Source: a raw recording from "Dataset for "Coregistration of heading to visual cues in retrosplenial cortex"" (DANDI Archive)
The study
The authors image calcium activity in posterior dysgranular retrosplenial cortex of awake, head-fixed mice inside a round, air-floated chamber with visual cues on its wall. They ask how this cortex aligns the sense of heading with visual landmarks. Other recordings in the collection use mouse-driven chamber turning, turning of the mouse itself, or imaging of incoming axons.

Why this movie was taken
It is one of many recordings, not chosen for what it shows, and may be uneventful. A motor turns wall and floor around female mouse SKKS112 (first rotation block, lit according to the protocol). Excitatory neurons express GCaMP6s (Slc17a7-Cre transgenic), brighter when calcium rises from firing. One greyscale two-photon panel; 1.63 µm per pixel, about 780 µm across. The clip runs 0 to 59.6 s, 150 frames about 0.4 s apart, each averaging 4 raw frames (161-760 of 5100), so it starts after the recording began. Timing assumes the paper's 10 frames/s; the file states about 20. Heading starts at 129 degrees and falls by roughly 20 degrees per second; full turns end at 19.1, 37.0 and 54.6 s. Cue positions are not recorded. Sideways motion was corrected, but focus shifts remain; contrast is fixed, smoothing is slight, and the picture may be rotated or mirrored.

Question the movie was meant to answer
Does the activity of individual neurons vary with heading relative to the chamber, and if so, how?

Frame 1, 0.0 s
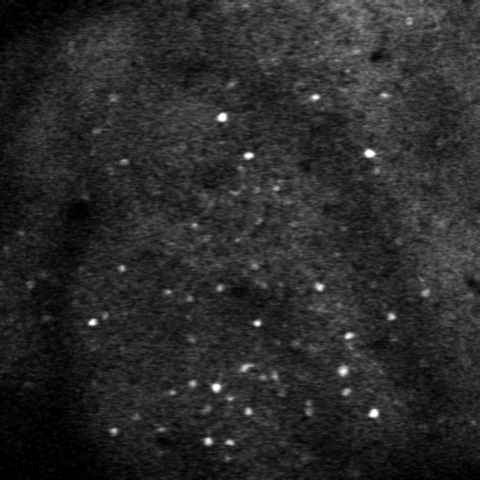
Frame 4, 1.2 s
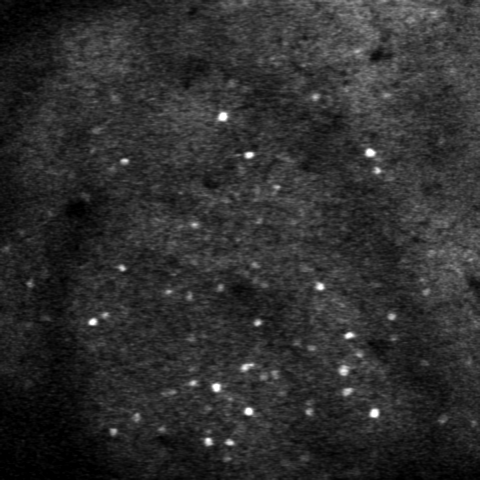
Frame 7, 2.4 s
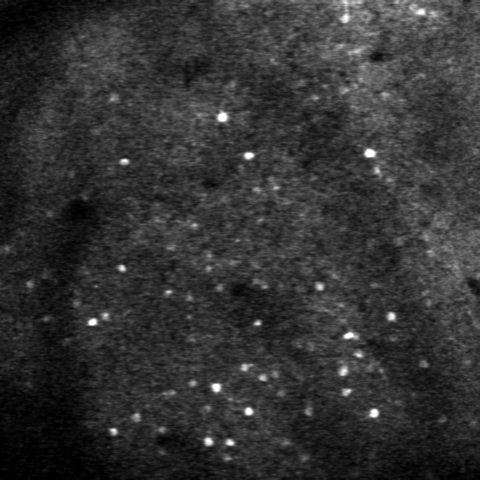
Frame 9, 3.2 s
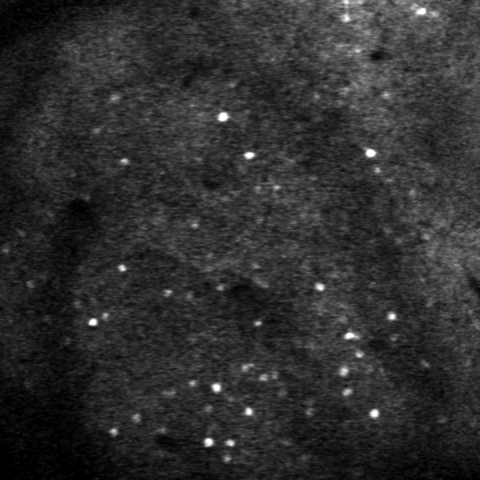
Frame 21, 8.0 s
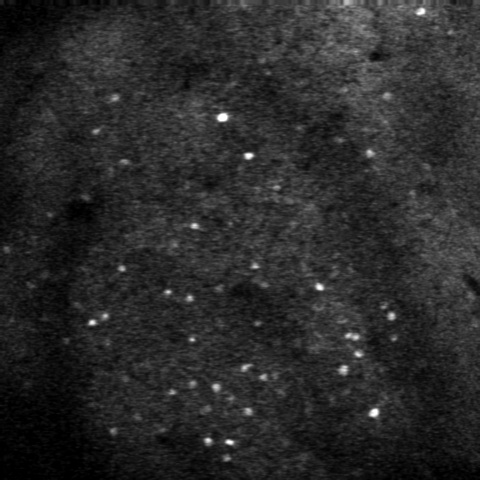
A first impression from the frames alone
Cells may be grouped into two sets: one active on turns 1 and 3 but quiet on turn 2, the other active mainly around turn 2. The notes treat missed turns cell by cell, but the misses appear to coincide. The cell below the vessel-like gap is visible at 0-2 s and about 10-16 s, near absent from about 18.8 to 42 s, and back from 44 to 56 s. The 8.8 s burst cell and two far-edge cells (one bright about 2-9 and 42-48 s, the other about 11-18 and 47-59 s) also skip or nearly skip the second turn. A dense-group cell is strong mainly at 25-34 s, the touching body only at about 33.6-40 s, and the isolated sparse-region cell is bright from about 28 to 46 s but dim at 8-16 s and after 48 s. Inference: the population may switch between configurations over about 20-40 s, gating heading responses. Causes could include arousal, stepping or an internally generated slow sequence. It would explain why individual tuning looks unreliable. A slow depth change that returns to its starting plane on turn 3 is the main competing explanation. Cells were picked by eye, so selection is a serious risk.

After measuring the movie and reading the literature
Compass-area activity may repeat slower than the surroundings
While a chamber turned around a head-fixed mouse every 18 seconds, activity in a direction-sensing brain area came back to the same pattern once after about 40 seconds, so cells that seemed to skip a turn were following something slower than the room, seen clearly in two recordings of one mouse.

What could not be settled comes first. Whether the cycle repeats, and whether it is driven by the turning, needs the full 5100 frames; each clip holds only one return. Lighting, cues, running and pupil are not available, and heading alignment cannot be checked. A coherently drifting population would match the main clip's return in 8% of simulations and the second recording's in 2%.

The first reader noticed cells active on turns 1 and 3 and quiet on turn 2, and others the reverse. Most named traces agree, though edge A fires on turn 2 as well and the isolated cell is also bright at the start. Among 84 automatically found cells, turn 2 is the odd turn in 37, where 25 are expected; the other 47 fit neither set.

Two alternating states fit less well. Turn 1 does not resemble turn 3 as a whole: similarity is negative at 25 s, positive at 37-42 s, and negative at 49 s, along a diagonal and not an antidiagonal. Per cell, 38 of 84 repeat at 40 s with r above 0.5, against 18 expected, and only 6 of 84 at 18 s, the chamber's period. The return comes after 777 degrees of turning (753-816), not 720.

In the same mouse, 5715 returns at 39.2 s, in 122 of 194 cells where 48 are expected. Two other mice do not; a third (5730) is weakly positive, 50 of 153 against 29; head turning in the same mouse is not. Matched cells keep their order only weakly.

Averaging four frames (0.4 s) and rigid registration cannot create a 40 s return. The one-minute excerpt can: it makes a single chance return look like a cycle, and only its first and last 20 s are compared. Vessel contrast is steady, and removing vessel similarity leaves the return in both clips, although in 5715 the two are related (r 0.51) and masked background follows the cells, so focus is unlikely rather than excluded.

Seen, then: one directional return at about 40 s in two recordings of one mouse. Inferred, at about one in three: an internal heading running at under half the chamber's speed. A self-paced sequence is nearly as likely. The nearest opened work is coherent drift in thalamic head-direction cells (PMC10060160), followed by entorhinal minute-scale sequences (PMC10781645). The source passages report cells tracking the chamber and do not describe this.

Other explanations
1. Self-paced sequence near 40 s, not driven by the turning: fits equally well because speed hardly varies; the weak 40 s return in another mouse (5730) slightly favours it; about 25%.
2. Chance return of a coherently drifting population: 8% and 2% in simulation; the simulated dimension (8) was assumed, and a second ring-diffusion simulation was too noisy to count. About 15%.
3. Two arousal or stepping states (first reader): predicts blocks; main and 5715 show a lag-dependent band. No running or pupil data, so not tested directly. About 10%.
4. Focus change: vessel contrast varies 0.596-0.610, shifts s.d. below 0.2 px; out-and-back focus should give antidiagonals. In the main clip, vessel-core similarity is unrelated to cell similarity (r 0.02), and recurrence survives its removal (0.175); in 5715 it is related (r 0.51) but 0.23 survives. Masked background follows the cells (r 0.86): neuropil, faint cells or focus. About 8%.
5. Heading-to-frame mismatch near 2.2-fold in the file: cannot be tested for these two files; about 7%. It would alter the gain claim, not the 40 s return.
6. Selection by eye: does not explain the population effect, since cells were detected automatically.

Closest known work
PMC10060160 (passages read), nearest: thalamic head-direction cells of freely moving mice drift coherently without cues and follow slow cue rotation. Same: internal heading separable from true heading. Differs: thalamus, free movement, cue followed. Left as new, if the reading holds: retrosplenial cells of a head-fixed mouse not following a turning, cue-bearing chamber.
PMC9770022 (passages read): rat thalamic cells underestimate angular velocity at the start of head-fixed rotation; landmarks spare preferred directions. Differs: animal rotated; no sustained half-speed cycle in the passages read.
PMC10781645 (passages read): ultraslow sequences in entorhinal cortex of mice running in darkness, absent in parasubiculum and visual cortex. Differs: area, darkness, no turning environment. Nearest if the sequence is self-paced.
PMC10932540 (abstract only): retrosplenial and thalamic head direction nearly synchronous.
PMC10082791 (source, passages read): heading-locked tuning, which these two clips do not show at population level.

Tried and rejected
Gain scan by harmonic fit: always chose the lowest gain, so it gives no support for 0.46. Order match 5717 to 5714 (56 cells): none, p 0.15 or more, though pairwise similarity was slightly positive (r 0.08, p 0.013). The 40 s sorted raster is circular by construction and not used. Saturated-cell area as a focus proxy: inconclusive. Ring-diffusion null: 0/400, discarded as poorly matched. Once-per-turn heading locking of the population: not supported in the two clips; a small tuned minority is not excluded.

